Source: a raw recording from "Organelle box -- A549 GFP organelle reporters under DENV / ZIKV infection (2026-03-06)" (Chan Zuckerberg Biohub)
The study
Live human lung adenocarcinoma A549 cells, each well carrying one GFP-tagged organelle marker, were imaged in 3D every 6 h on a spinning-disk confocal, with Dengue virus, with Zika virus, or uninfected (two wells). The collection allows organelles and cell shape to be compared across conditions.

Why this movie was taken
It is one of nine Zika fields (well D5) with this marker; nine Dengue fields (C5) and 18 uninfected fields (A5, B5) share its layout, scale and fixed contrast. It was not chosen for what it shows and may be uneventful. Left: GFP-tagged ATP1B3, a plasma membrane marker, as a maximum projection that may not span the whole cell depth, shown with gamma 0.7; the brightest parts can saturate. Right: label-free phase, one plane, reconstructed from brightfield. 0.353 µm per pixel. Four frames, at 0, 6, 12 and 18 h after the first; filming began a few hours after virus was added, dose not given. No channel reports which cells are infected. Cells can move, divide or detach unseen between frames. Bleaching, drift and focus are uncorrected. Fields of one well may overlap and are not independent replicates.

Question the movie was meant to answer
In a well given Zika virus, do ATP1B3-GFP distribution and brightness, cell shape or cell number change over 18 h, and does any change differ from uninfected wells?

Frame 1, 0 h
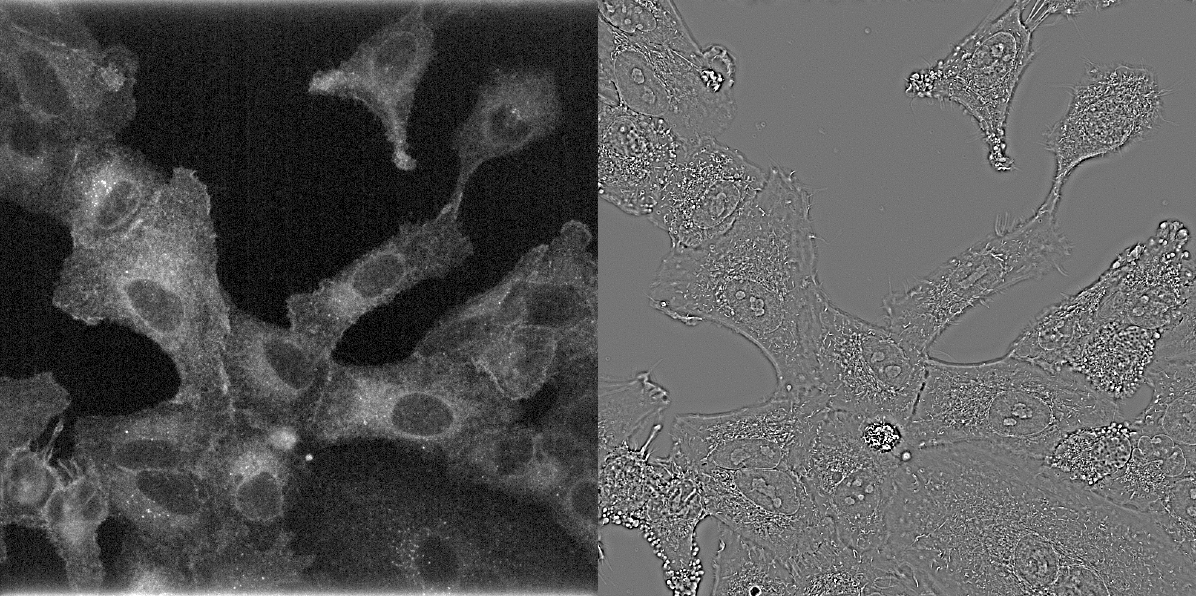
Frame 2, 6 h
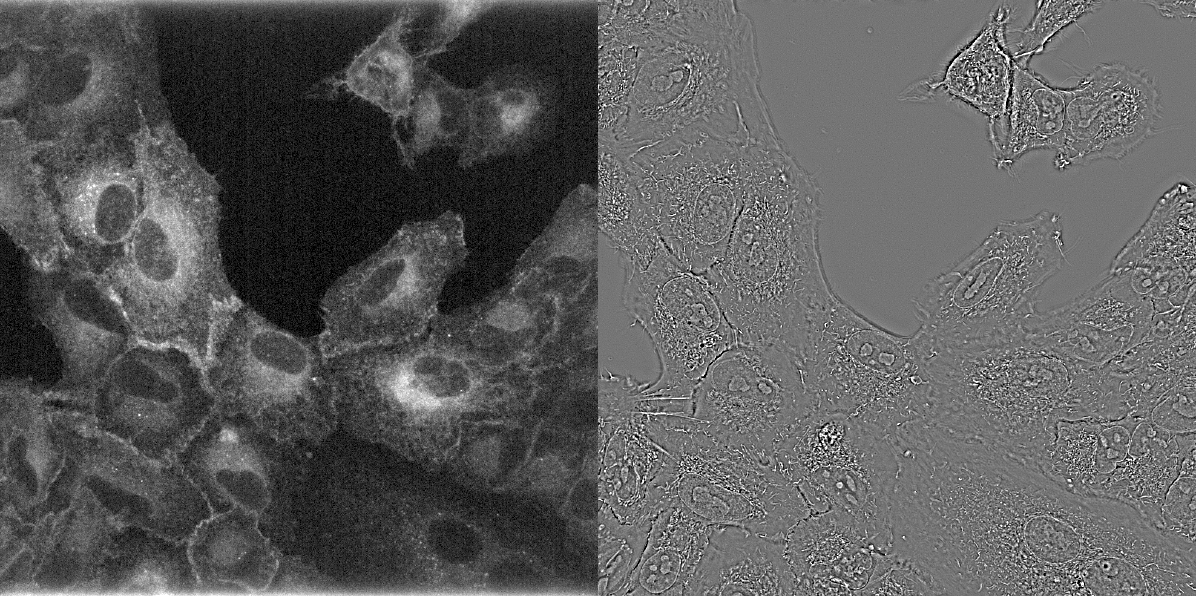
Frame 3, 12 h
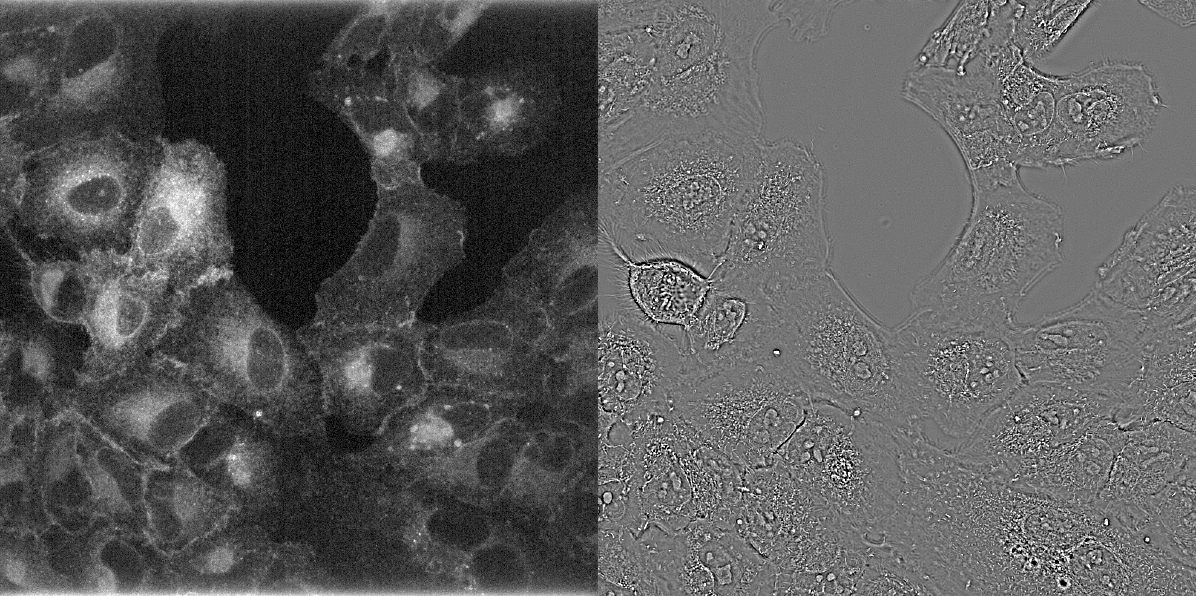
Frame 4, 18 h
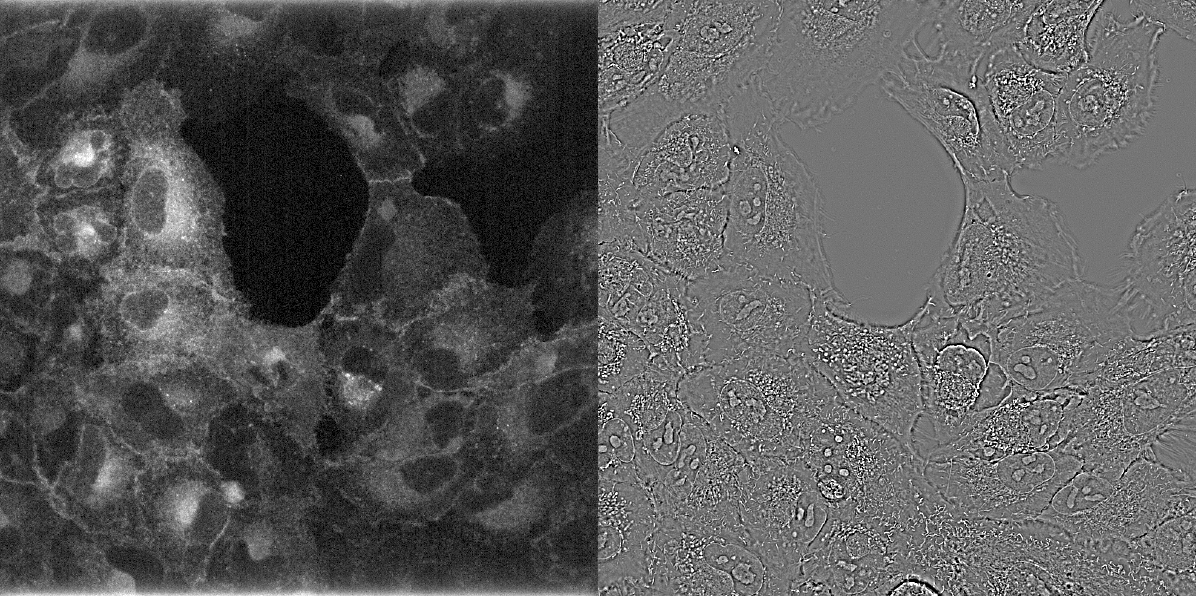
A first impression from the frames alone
Compact juxtanuclear ATP1B3 pools become common over 18 h, more than in the uninfected fields examined. Seen: diffuse perinuclear ATP1B3 haze gives way in many cells to compact patches on one side of the nucleus, some flattening or notching it. Earlier counts rise from about 4 to 10 here and 0 to 11 in a second Zika field, but stay at 0 to 4 in four uninfected fields. Known: Zika gathers ER beside the nucleus, and β subunits mature through ER and Golgi. Inference: ER-retained pump may be swept into a virus-reorganised ER mass, so a surface marker reports a biosynthetic compartment. Golgi or recycling membranes could look the same, a well effect remains possible, and infected cells are unmarked.

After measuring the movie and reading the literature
Pump protein gathers beside nucleus in virus wells
In three filmed fields from one Zika well and one Dengue well, a fluorescent sodium-pump subunit that normally marks the cell surface increasingly stood out as compact lumps beside the nucleus over 18 hours, far more often than in uninfected wells, perhaps because some of it sits in the endoplasmic reticulum that these viruses are known to pull together.

What could not be tested comes first: no channel marks infected cells, ER, Golgi or viral RNA, surface ATP1B3 was not measured, and there is one well per virus. The pattern is seen; its cause and compartment are inferred.

Na,K-ATPase beta3 (ATP1B3) is made in the ER, passes the Golgi and works at the surface. Here its GFP marks cell borders, but also a perinuclear haze, with or without virus, and in some cells a nuclear rim.

The reader's observation holds as counts per field. Patches above twice the local cell mean numbered 3, 8, 17, 12 over 0-18 h in the main Zika field, 0, 3, 13, 10 in a second field of that well, and 5, 10, 16, 20 in a Dengue field. Three uninfected fields from two wells stayed at 1-5. At 18 h that is 42 patches in three virus fields against 4 in three controls. A shuffled count, imperfectly blind, gave 13-20 against 2-5. Cover and saturation do not explain it.

Several measurements narrow this. Absolute-threshold counts do not separate the groups; in-cell median GFP fell or stayed level with virus and rose in controls, so patches stand out partly because the rest is dimmer. At 1.5x the groups almost overlap. Both Zika fields decline from 12 to 18 h. One control field has compact patches in multilobed cells. The claim is therefore relative compaction, not accumulation. A maximum projection could also turn virus-induced heaping of cytoplasm into a patch.

The best explanation, at about 58%, is known flavivirus biology seen through an unusual marker. Zika and Dengue gather ER into perinuclear compartments (PMC10754076); in A549, Zika and West Nile replication vesicles collect on one side of the nucleus (PMC13288479). Position and shape match. Median size, 60-83 µm2 at 12-18 h, lies in the published 50-300 µm2, though 11 of 42 patches at 18 h are smaller and control patches are alike in size. Golgi or recycling membrane is the main rival. Plate rows and inoculum are confounded with virus. ER retention of the beta subunit occurs under another stress in alveolar cells (PMC7073107), but is not shown here.

The Dengue field, absent from the reader's note, shows the effect too, so nothing here is Zika-specific. What is new is small: ATP1B3-GFP shows this pattern in two virus wells. Ten searches of open literature found no report of it. Whether it can serve as a readout of infection needs further wells and staining for dsRNA, calnexin and GM130.

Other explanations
(1) Golgi or recycling membrane near the centrosome: about 20%. For: same place, compact. Against: DENV/ZIKV are reported to expand or disperse GM130 Golgi, but in other cell lines at 48 hpi (PMC8648732). Not excluded.
(2) Plate position, inoculum or clone mix: about 12%. Virus wells are rows C and D, control wells rows A and B, one column, so position and inoculum are confounded with virus. Two virus wells agree and two control wells agree; more wells would be needed.
(3) Shape plus projection: about 10%. Infection could heap cytoplasm beside the nucleus, and a maximum projection would show that as a patch without any change in ATP1B3 placing. Equal cover in controls argues against crowding, not against virus-induced thickening. Untested.
(4) Aggresome-like heap of misfolded pump: counted inside the best explanation, because ER and aggresome markers cluster together.
(5) Confluence, saturation, repeated frames: do not explain it. Bleaching: whole-field GFP rises in every field (virus 8.75 to 10.23, 6.87 to 9.75, 11.23 to 11.44; controls 8.3-9.2 to 11.7-11.9; other9 8.85 to 12.91), though less with virus in two of three; uneven bleaching would not form one-sided patches. Focus was not tested.

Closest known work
Nearest: PMC13288479 (opened, excerpts): in A549, ZIKV and WNV replication vesicles, GRP78, ubiquitin and (WNV) calnexin in one juxtanuclear cluster; fixed cells; no Dengue or Na,K-ATPase in the passages read. PMC10754076 (opened, excerpts): ER reporter concentrated in perinuclear compartments with ZIKV and DENV, live in HeLa; no surface marker in the passages read. Left as new: only that an ATP1B3-GFP surface marker shows a similar pattern in these virus wells. Others opened in excerpts: PMC7708840 (dense central ER crescent in ZIKV-infected U87); PMC9640912 (live perinuclear ER signal rises with DENV); PMC7073107 (Na,K-ATPase beta retained in ER of alveolar cells under high CO2, no virus); PMC7363852 (pump inhibitors block ZIKV; no localisation found); PMC8648732 (Golgi expansion). PMC8192048 (pump maturation in ER): search opening only.

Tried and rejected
Absolute-intensity counts: no separation, so patches are not claimed to be brighter in absolute terms. Threshold 1.5x: mostly ordinary perinuclear haze. Phase texture: small and inconsistent over time, not used. Following one cell from haze to patch: upper-left cells in main look continuous, but 6 h gaps prevent certain identity. Duplicate frames: only frames of the same movie correlate above 0.6. One planned literature search was refused at the limit.

